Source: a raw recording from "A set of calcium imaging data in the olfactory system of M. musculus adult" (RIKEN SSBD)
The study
In vivo two-photon GCaMP imaging of the adult mouse olfactory system (sensory neuron cell bodies, their axon terminals in bulb glomeruli, and mitral/tufted cells), comparing activity during different nasal airflows and during odors at several dilutions.

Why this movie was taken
One recording of many; the series has octylamine 1:100 under continuous airflow (this file) and under periodic artificial sniffs, one per 0.6 s. Filmed here: olfactory bulb mitral/tufted cells (dendrites in glomeruli, inferred) in a living mouse; GCaMP (variant not recorded) brightens when calcium rises. Odor, dilution and airflow are inferred from file labels; the odor itself may be pulsed. Stimulus times are not recorded; odor onset is inferred at about 54 s and its end is unknown. Both panels show the same 509 x 24 µm strip. Top, gray: fluorescence, fixed contrast, lightly smoothed. Bottom: dF/F against the mean of 47-52 s, 4 µm blur: black no change, red +30%, yellow +80%, white +150% or more, blue -25%, cyan -50%. 207 frames, 0.106 s apart, each the mean of 3 scans, 47.0-68.8 s of a 76 s recording. No motion or bleaching correction, so shifts or drift can mimic signal; detector offset not subtracted. No breathing trace.

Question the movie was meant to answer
Under continuous airflow, does fluorescence along the strip change around the inferred odor time, and if so where, in which direction and with what time course?

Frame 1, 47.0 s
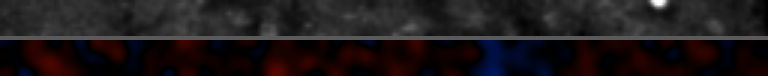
The mitral and tufted cells here, the olfactory bulb's output neurons, are resting before the inferred odor time. Each normally sends an apical dendrite into one glomerulus, where axons of sensory neurons sharing a receptor release glutamate; periglomerular, short-axon and granule cells inhibit or reshape the response. GCaMP reports the calcium that enters the dendrites through voltage-gated channels and NMDA receptors, so it brightens with excitation, and it can dim if inhibition silences ongoing firing.

Mouse glomeruli are typically 50-100 µm wide, so this 509 µm strip could cross several, though no clear borders show in the dim, mottled neuropil. One compact, very bright profile at the strip edge could be a soma or a strongly labelled process; its brightness alone does not mean it is active.

Against the 47-52 s mean, most of the tissue differs only slightly, with weak scattered increases and one modest patch of decrease. These probably reflect spontaneous activity, noise or small tissue shifts, and one frame cannot separate them.

Sniffing normally packages odor into rhythmic bursts of input. Continuous airflow removes the imposed sniff rhythm, so the test is whether octylamine, an amine, excites or suppresses particular glomeruli, and whether that response lasts or adapts.

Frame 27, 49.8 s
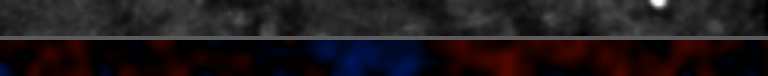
The mitral and tufted cells stay at a fluctuating baseline, with no lasting rise or fall. The fluctuations are spatially organized, though: one central stretch of neuropil about 80 µm long rises and dips largely as a unit, by roughly 5-10%, reversing within about half a second. The stretch beside it sometimes dips with it (47.4 s) and sometimes brightens slightly while it dims (49.3 s). At 49.5 s about 70 µm of neuropil at one end of the strip brightens alone to about +10% while the center is low, so it is a second independent unit. Visible structures hold their lateral positions, so sideways movement is an unlikely cause, but small focus shifts remain possible.

That size and partial independence fit single glomeruli, giving a functional hint of the borders the dim neuropil did not show. In other work, mitral and tufted dendrites sharing a glomerulus are synchronized by gap junctions, glutamate spillover and bursting external tufted cells. Here the drive is probably spontaneous or airflow-evoked receptor input; the latter is known from other preparations even with unpatterned airflow [PMC13116878]. Any odor response must outlast or exceed these swings.

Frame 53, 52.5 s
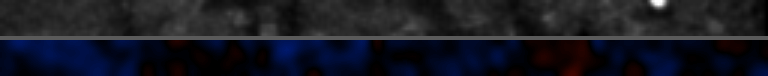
The mitral and tufted dendrites of the central, putative glomerulus are firing in brief shared bursts, still before the inferred odor onset. After about a second at roughly 5-10% below the reference, this 75-80 µm territory brightens almost as a whole to about +15-25% at 51.1-51.2 s, falls to about 5% below reference by 51.7 s, peaks again at +15-25% at 52.1 s and is back at or slightly below reference by 52.5 s. Fine, process-like threads within it brighten too, while the neighbouring neuropil stays near its own baseline. Such sharp confinement makes a focus shift unlikely and strengthens the single-glomerulus reading.

Because the 47-52 s reference includes active moments, the earlier dips are probably quiet gaps between bursts rather than inhibition below rest. External tufted cells can burst spontaneously and synchronize a glomerulus in other work; airflow could also drive receptor axons here. An octylamine response must therefore exceed or outlast these roughly 20-25% bursts, or recruit other glomeruli.

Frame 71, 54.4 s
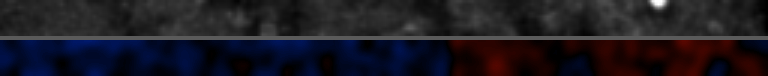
The mitral and tufted dendrites of several putative glomeruli take turns firing weak, brief bursts against a slightly falling background, and none of this yet exceeds spontaneous activity. The central territory fires again at 52.8-53.4 s, reaching only about +5-10%, and is below reference by 53.5 s. At 53.8 s a stretch of about 65 µm at one end of the strip brightens alone by under 10%, then falls quiet. Bursting is therefore not special to the central glomerulus, and the staggered timing suggests that each has its own local drive rather than one shared rhythm.

Between 54.1 and 54.4 s about 190 µm of neuropil, from beyond the central territory almost to the other end, rises together to about +5%. Its inner part had reached reference by 54.1 s, while its outer portion was still about 10% below. This joint activation falls at the inferred odor onset and could be the first octylamine-driven receptor input, but it is smaller than the earlier central bursts. Only persistence or further growth would separate it from spontaneous activity.

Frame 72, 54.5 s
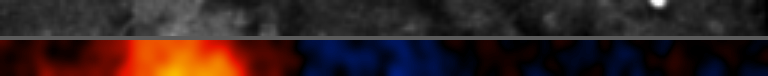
The mitral and tufted dendrites of one putative glomerulus, quiet until now, are strongly and synchronously excited, probably by the first octylamine-driven receptor input. Between 54.4 and 54.5 s a territory about 75 µm wide, lying between the central glomerulus and one end of the strip, jumps from slightly below reference to about +30-60%, at least twice the earlier bursts. Its raw fluorescence brightens too, while the compact bright profile elsewhere is unchanged, arguing against a focus shift.

Such a rise within one 0.1 s frame suggests near-simultaneous glutamate release from many receptor axons, perhaps amplified by external tufted cells and dendritic coupling. The flanks reach only about +5-15%, from weaker activation or scattered light. The central territory stays about 5% low, much as it was before the jump, so this is no evidence of new lateral inhibition.

The broad joint activation at 54.4 s has already collapsed, so it was probably another spontaneous burst, not the odor response.

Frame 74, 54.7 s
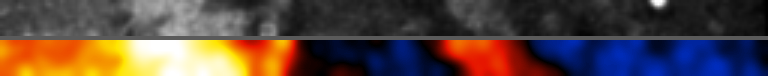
Octylamine is probably now recruiting several glomeruli in sequence, which supports the odor-response reading. Mitral and tufted dendrites in the first territory climb steeply to beyond +100% by 54.6 s and reach about +150% in places at 54.7 s, several times the earlier bursts. The neuropil toward the nearer end catches up later, from about +25% to +45-65% in the last 0.1 s, as the core's raw fluorescence slows. That delay makes scattered light alone an unlikely source and suggests a separate, later-driven glomerulus.

Beyond the still-quiet central territory, a stretch about 50 µm wide jumps from roughly +5% to +30-40%. Lower receptor affinity could explain such 0.1-0.2 s lags, since receptor axons then take longer to reach firing threshold.

Meanwhile about 120 µm at the far end falls from near reference to 10-15% below it as the first territory peaks. Lateral inhibition through short-axon or granule cells could do this, but earlier quiet gaps were almost as deep; only persistence or repetition would distinguish them.

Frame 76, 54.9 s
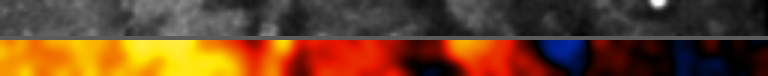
The first-recruited glomerulus has probably passed its initial peak while excitation spreads to others. Its mitral and tufted dendrites fall from about +135% at 54.7 s, on average, to roughly +115%, then +80%, and their raw fluorescence dims, so calcium entry has dropped sharply. Periglomerular feedback inhibition of receptor terminals and dendrites could end such a burst, as could a dip in input. The neuropil toward the nearer end peaks later, near +75% at 54.8 s, and then slips to about +60%, supporting separately timed drive.

The central glomerulus now joins: about 65 µm goes from slightly below reference to barely above it, then jumps to about +30% at 54.9 s. That only slightly exceeds its spontaneous bursts, so odor recruitment is unproven. The stretch beyond it holds near +40%.

Most of the far end returns to about reference, leaving one 30 µm patch low, by about 15% at its core. The dip there therefore lasted only about 0.3 s; brief inhibition during the first glomerulus's peak would fit, as would a quiet gap, but sustained suppression would not.

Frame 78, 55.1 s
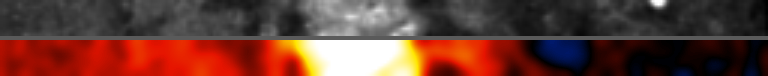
Octylamine has now almost certainly recruited the central glomerulus too, which settles the doubt left at 54.9 s. Its mitral and tufted dendrites climb from about +30% to +80%, then to near +150% or more, within 0.2 s across roughly 75 µm. That is at least six times its spontaneous bursts, with patches and short processes brightening in the raw signal. It follows the first glomerulus by nearly 0.5 s. Weaker or slower receptor input could explain the lag, as could early local inhibition that has now lifted.

The first glomerulus falls to about +30%, and the neuropil toward the nearer end to +20-25%. Both were already declining before the central jump, so that jump did not start their decay. Feedback inhibition, receptor adaptation or a dip in input remain possible. The stretch beyond the center eases only slightly, to about +35%.

One 30 µm patch stays low, by about 15% at its core, which could be local suppression, but it is still too brief to tell.

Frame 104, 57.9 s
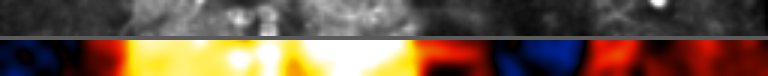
Octylamine now drives the first glomerulus rhythmically and the central one continuously, so the response clearly outlasts the spontaneous bursts. The first glomerulus's mitral and tufted dendrites peak near +120-135% at 55.4, 56.0, 56.6, 57.2 and 57.8 s, with troughs of +40-55% between. This regular 0.6 s cycle was absent before odor, argues against lasting receptor adaptation and suggests input arriving in pulses, probably pulsed odor; mitral and tufted cells can follow such pulses in other work [PMC9145232]. Two compact profiles about 12 µm wide between the glomeruli, probably juxtaglomerular tufted somata, cycle too but stay bright through the troughs, perhaps because somatic calcium clears slowly.

The central dendrites stay near or above +140% for almost 3 s with little rhythm, though their raw fluorescence shows an early decline hidden by the ceiling of the relative scale. Strong drive or slow clearance may smooth the pulses there.

The far end cycles as well, dipping 10-15% below reference at each first-glomerulus peak and rising 0.15-0.2 s later, up to about +30% by 57.9 s. The 30 µm patch stays about 5-15% low, deepest near those same peaks, which favours local suppression. The neuropil toward the nearer end settles near reference, so its response was transient.

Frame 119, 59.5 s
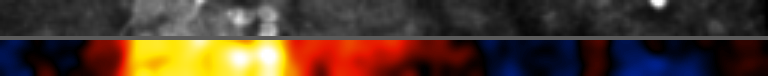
Octylamine drive to the central glomerulus is now fading, while the first glomerulus keeps firing in rhythmic bursts. The central mitral and tufted dendrites slide from about +140% at 57.9 s to +90-100% at 58.6 s and +25-30% at 59.5 s, without rebounding. The same indicator lets the first glomerulus roughly halve within 0.3 s, so the slower central fall probably reflects gradually declining input or adaptation, plus calcium clearance. Odor ending everywhere is less likely, because the first glomerulus still returns to about +110%.

Its peaks near 57.8, 58.4, 59.0-59.1 and 59.6 s, with troughs of +40-45%, continue the 0.6 s cycle (about 1.7 Hz). Such constancy fits pulsed odor better than recurrent bursting. The far end keeps the same period but peaks 0.1-0.2 s later, and its response grows: its peaks climb to about +30-35% and its troughs lift from about -10% to near reference. Delayed recruitment, facilitating input or fading inhibition could cause this.

The 30 µm patch dips about 10% at each first-glomerulus peak and returns to reference in each trough. Its suppression is therefore phasic, as lateral inhibition paced by the same drive would be.

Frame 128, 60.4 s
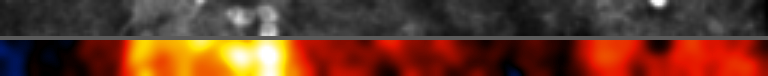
The first glomerulus and the far end of the strip keep firing at the shared 0.6 s period, with the far end delayed and still strengthening. The first glomerulus's mitral and tufted dendrites are high at 59.5-59.7 s, fall to about +40% by 59.9 s, rebound to +95-115% at 60.1-60.3 s and are falling again at 60.4 s. About 120 µm at the far end jumps from near reference to +30-35% at 59.7 s, sinks to near reference by 60.1 s and jumps to about +40-45% at 60.3 s, its largest response so far, so it peaks about 0.1 s later. The lag is better read as a delayed response to the same drive than as independent firing. Pulsed odor would fit; breathing is less likely, since these territories showed no such rhythm before odor.

The compact bright profile stays near reference while neuropil around it rises, which argues against tissue movement.

The central glomerulus only slips from about +30% to +20%, with at most faint cycles. The somata-like profiles stay bright through the trough, consistent with slow calcium clearance.

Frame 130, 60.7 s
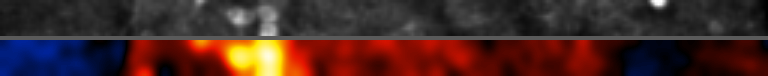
The glomeruli on both sides of the central one fall quiet together, as expected if the rhythmic drive has paused. The first glomerulus's mitral and tufted dendrites drop from about +60% at 60.4 s to +30%, then to about +15%, their deepest trough since the odor response began. The far end falls alongside them, from about +30-35% to near reference, with one patch slightly below. Its lag in rising therefore does not clearly extend to the decline.

The 30 µm patch between the center and the far end, low through most of the odor response, rises at the same time to about +10-15%. Its suppression therefore lifts as the first glomerulus loses its drive, which supports inhibition tied to that drive.

About 80 µm toward the nearer end sinks to about 10% below reference, with a sharp edge at the first glomerulus. This could be a gap in ongoing firing or lateral inhibition; it is little deeper than pre-odor dips.

The central glomerulus stays near +15-20%, and the compact bright profile is steady, so a general focus shift is unlikely. The two somata-like profiles ease only slightly, consistent with slow calcium clearance or continued firing. One deep trough cannot show whether octylamine drive is ending.

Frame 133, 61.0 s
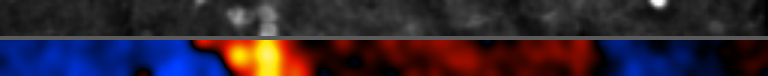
The first glomerulus has now lost its octylamine excitation, and its mitral and tufted dendrites have gone below their pre-odor average. From about +15% at 60.7 s they cross reference by 60.8 s, when the next burst of the 0.6 s cycle was due, and reach about -20% in places by 61.0 s, erasing the sharp edge with the nearer end, which stays 10-15% low. The missing burst points to the pulsed drive having stopped. The dip is deeper than the 5-7% dips before odor, so inhibition following excitation is plausible, through granule or periglomerular cells. Loss of the spontaneous firing included in the reference could also contribute.

Because the nearer end stays low as the first glomerulus shuts down, lateral inhibition driven by that glomerulus's ongoing output is now less likely there. Part of the far end also sinks to about -10%, consistent with odor ending.

The central territory fades to about +5%, with the half nearest the first glomerulus close to reference. The somata-like profiles stay near +70-100% beside silenced neuropil, from slow calcium clearance or continued firing.

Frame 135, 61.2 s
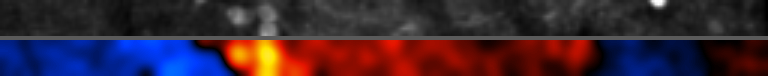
The central glomerulus's mitral and tufted dendrites become active again while the first glomerulus stays suppressed, so the two are now separately controlled. The central territory, about +5% at 61.0 s, rises to +10% by 61.1 s and to about +20% at 61.2 s, and the half nearest the first glomerulus joins. With the stretch beyond it near +15%, about 190 µm is now active together.

This is about as large as the center's own pre-odor bursts, so returning spontaneous or airflow-driven bursting is as likely as renewed octylamine drive.

The first glomerulus holds at about -20%, slightly deeper in one patch. That outlasts its quick troughs during the odor response and favours inhibition or lost baseline firing over a bulb-wide pause. The somata-like profiles ease toward +65-80%, as slow calcium clearance would predict. Part of the far end remains about 10% low.

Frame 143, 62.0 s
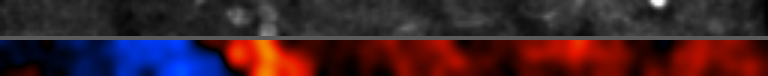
The first glomerulus's mitral and tufted dendrites stay suppressed while tissue on both sides recovers, so the suppression is now clearly local. They hold at about -20% for most of a second, easing only slightly by 62.0 s. The neuropil toward the nearer end climbs from about -12% to near reference, re-exposing a border that isolates a territory about 75 µm wide, the one octylamine excited first. Inhibition of that glomerulus's own cells or receptor terminals after strong firing, or loss of its baseline input, fits better than a bulb-wide pause.

At the far end, roughly 70 µm of neuropil rises from up to 10% low past reference by about 61.5 s to +15-20%. This gradual rise differs from its earlier abrupt jumps, suggesting less synchronous firing, though slow drift is possible. The central territory slips to a patchy +5-15%, while the neuropil bordering the far end strengthens slightly, so their joint activity is separating. The brightest somata-like profile declines smoothly to about +50-55%, supporting slow calcium clearance.

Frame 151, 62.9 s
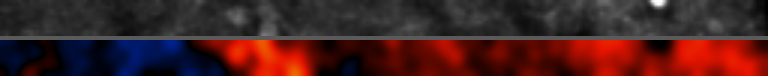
The first glomerulus is coming slowly out of its post-odor suppression, without any burst. Its mitral and tufted dendrites rise from about -15 to -20% at 62.0 s to roughly -5% by 62.9 s, still about -10% in places, earliest at the border facing the central glomerulus. The odor-evoked rises took only 0.1-0.2 s, so this looks less like synchronized receptor input than inhibition or a calcium-activated potassium current wearing off while baseline firing returns piecemeal. The nearer end only wavers around reference.

The far end's excitation spreads to about 120 µm and holds near +20-30% from 62.3 s, lacking its earlier quick cycles. Sustained, poorly synchronized firing, perhaps with relief from inhibition, would fit. The same territory rises this way after the odor response in a repeat under continuous airflow, and the compact bright profile stays near reference, so focus drift is less likely.

The central territory stays patchy at about +5%. The brightest somata-like profile eases only to about +45%, still consistent with slow clearance, while a small spot beside it strengthens slightly, so some local firing may persist there.

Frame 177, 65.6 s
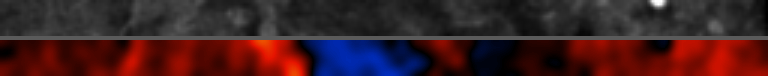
The central glomerulus's mitral and tufted dendrites now fall below their pre-odor average, while the first glomerulus finishes recovering. The first is still about 10% low at 63.3 s, reaches reference by about 63.5 s and gradually climbs to about +15%, as expected if inhibition wears off and baseline firing returns. Half of the central territory dips by about 10% at 63.3 s, partly recovers, then the whole sinks from 64.2 s to about -10 to -15% across roughly 75 µm.

Each glomerulus thus has its own late dimming, probably through local inhibition or lost baseline input. The central one comes some 5 s after its strong excitation ended, so a simple afterpotential is unlikely.

The nearer end brightens briefly to about +20-25% at 64.7 s, resembling a spontaneous burst, while the far end eases to +15-20%.

One somata-like profile fades, but the brightest signals beside the central border plateau near +45% until 65 s, then slip to about +40%. Slow calcium clearance alone, favoured earlier, no longer fits easily: continued firing is plausible, as is slight focus drift, since a thin process in the first glomerulus becomes clearer and stays.

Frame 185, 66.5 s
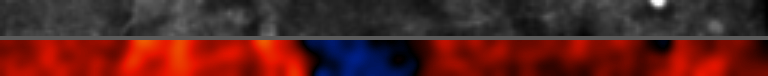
The first glomerulus's mitral and tufted dendrites go beyond recovery into renewed moderate excitation, while the central glomerulus stays locally low. The first territory climbs from about +15% at 65.6 s to +20-40% at 66.5 s, mostly after 66.2 s, and its raw neuropil brightens too. The nearer end brightens with it, from below +10% to about +20%, so the two share part of this event. It is slower and far weaker than the octylamine onset, so returning baseline or airflow-driven input, or rebound after inhibition, is more likely than a new odor response.

The central dimming eases from about -10 to -15% to close to reference by 66.2 s, then returns to about -5% as the first glomerulus strengthens. Lateral inhibition could link the two, but that change is too small to show it. The stretch beyond the center loses its remaining low patch by 66.0 s and settles near +10-15%.

Most of the strip except the center is now above reference. Slow focus drift could contribute, although the signals at the central border ease to about +35-40%.

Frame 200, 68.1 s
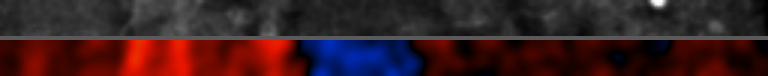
The central glomerulus's mitral and tufted dendrites sink back as activity elsewhere wanes, which weakens the lateral-inhibition link I raised at 66.5 s. The central territory ends near -10 to -15% across almost its full 75 µm, with the side facing away from the first glomerulus falling last. The first glomerulus meanwhile eases from about +30% to +20-25%, so its output is not rising as the center deepens. Sustained inhibition from unseen circuits or lost baseline input to the central glomerulus fits better.

The other territories also fade: the nearer end, the stretch beyond the center and the far end slip from about +15-20% to roughly +5-10%. Such a broad decline of about 10% could reflect falling airflow-driven input, but slow focus drift or bleaching could do the same.

Within the first glomerulus, narrow bands, some over visible processes, stay near +30%. A few dendrites may keep firing, or may have drifted into focus.

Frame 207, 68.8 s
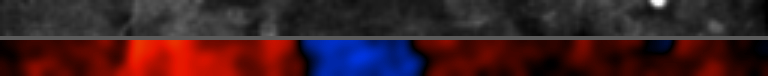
The bulb ends the movie in a mixed after-state rather than back at its pre-odor pattern. The central glomerulus's mitral and tufted dendrites hold near -10 to -18% across about 80 µm with almost fixed borders. This dimming varies less than the neighbouring activity, favouring steady inhibition or lost baseline input over brief gaps between bursts.

The first glomerulus dips slightly around 68.3 s, then returns to about +25% by 68.8 s as the neuropil between its narrow bands fills in. This modest rise suggests weak shared firing, though it barely exceeds frame-to-frame flicker. The bands themselves barely change, so focus drift may still contribute to them. Elsewhere tissue wavers around +5-10%, so the broad decline noted at 68.1 s has not continued.

Overall, under continuous airflow, neighbouring glomeruli responded around the inferred octylamine time with different onsets, rhythms and durations. The first glomerulus's suppression after the response recurs in repeats with the same odor, so it is probably a consequence of it. The central decline does not: in a repeat under continuous airflow that territory ends only near its reference, and under artificial sniffs it ends above it.

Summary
Mitral and tufted cells collect receptor-axon input in glomeruli, where local interneurons shape their output; GCaMP reports the resulting calcium. Before the inferred odor time, putative glomeruli fired brief, staggered bursts of up to about +20-25%. Between 54.4 and 54.5 s the first glomerulus jumped to about +50%, averaging about +135% at 54.7 s. The neuropil toward the nearer end and the stretch beyond the center followed within 0.2 s, and the central glomerulus nearly 0.5 s after the first. The center then stayed near or above +140%, close to the scale's ceiling, for almost 3 s and faded to about +30% by 59.5 s. The first glomerulus instead fired ten bursts, one per 0.6 s, until 60.2 s. The far end followed the same period with a lag, and its bursts grew from about +10% to +40-45%. A 30 µm patch between the center and the far end was held slightly low, most at each first-glomerulus peak. At 60.4-60.7 s the rhythm stopped, the patch recovered, and the first glomerulus sank to about -20%, recovering by 63.5 s. It ended moderately active, while the center sank after 64.2 s and ended 10-18% low.

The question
Yes: fluorescence changes strongly near the inferred odor time, in confined territories, at several times the earlier bursts and too locally and quickly for drift or bleaching. Responses differ by place: transient toward the nearer end (to about 55.5 s), sustained in the center (55.1-58.2 s), rhythmic in the first glomerulus (54.5-60.6 s), and rhythmic and growing at the far end. Decreases are smaller: the phasic dip in the 30 µm patch during the response (about 5-15%), the first glomerulus afterwards (61.0-63.3 s), and the center late (65.6-68.8 s). A repeat under continuous airflow shows the same order of recruitment, rhythm, growing far end, low patch and after-suppression, so these probably belong to the odor response. The late central decline is not reproduced. Stimulus times and a blank trial are still missing, so octylamine as the cause remains an inference.

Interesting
First, the first glomerulus and the far end cycle at 0.6 s without imposed sniffs. That is exactly the sniff period of the companion trials, yet it is absent before and after the odor response here. In the continuous repeat, response and rhythm both shift by 0.3 s, so the cycle is locked to odor onset. Pulsed odor is therefore likelier than breathing or recurrent bursting; mitral and tufted cells follow odor pulses in other work [PMC9145232]. The rhythm is sure, its source inferred. Recording respiration and odor concentration would decide.

Second, one drive produces opposite local phases: the first glomerulus peaks, the 30 µm patch dips at about the same moment, and the far end peaks 0.1-0.2 s later and strengthens cycle by cycle. Lateral inhibition, different receptor latencies or facilitation could explain this. The timing is fairly sure, the mechanism unknown. Receptor-terminal imaging and local GABA-receptor block would test it.

Third, the first glomerulus is suppressed for about 2.5 s after its response, in every trial compared, while somata-like profiles beside it decay slowly. The brightest signals near the central border hold near +45% until 65 s before fading to about +25% or less by the end. Slow somatic calcium clearance explains the early part; lingering tufted-cell firing or focus drift could explain the rest. Confidence in the suppression is high, in the lingering firing low. Targeted electrical recording and motion-corrected volumetric imaging would decide.

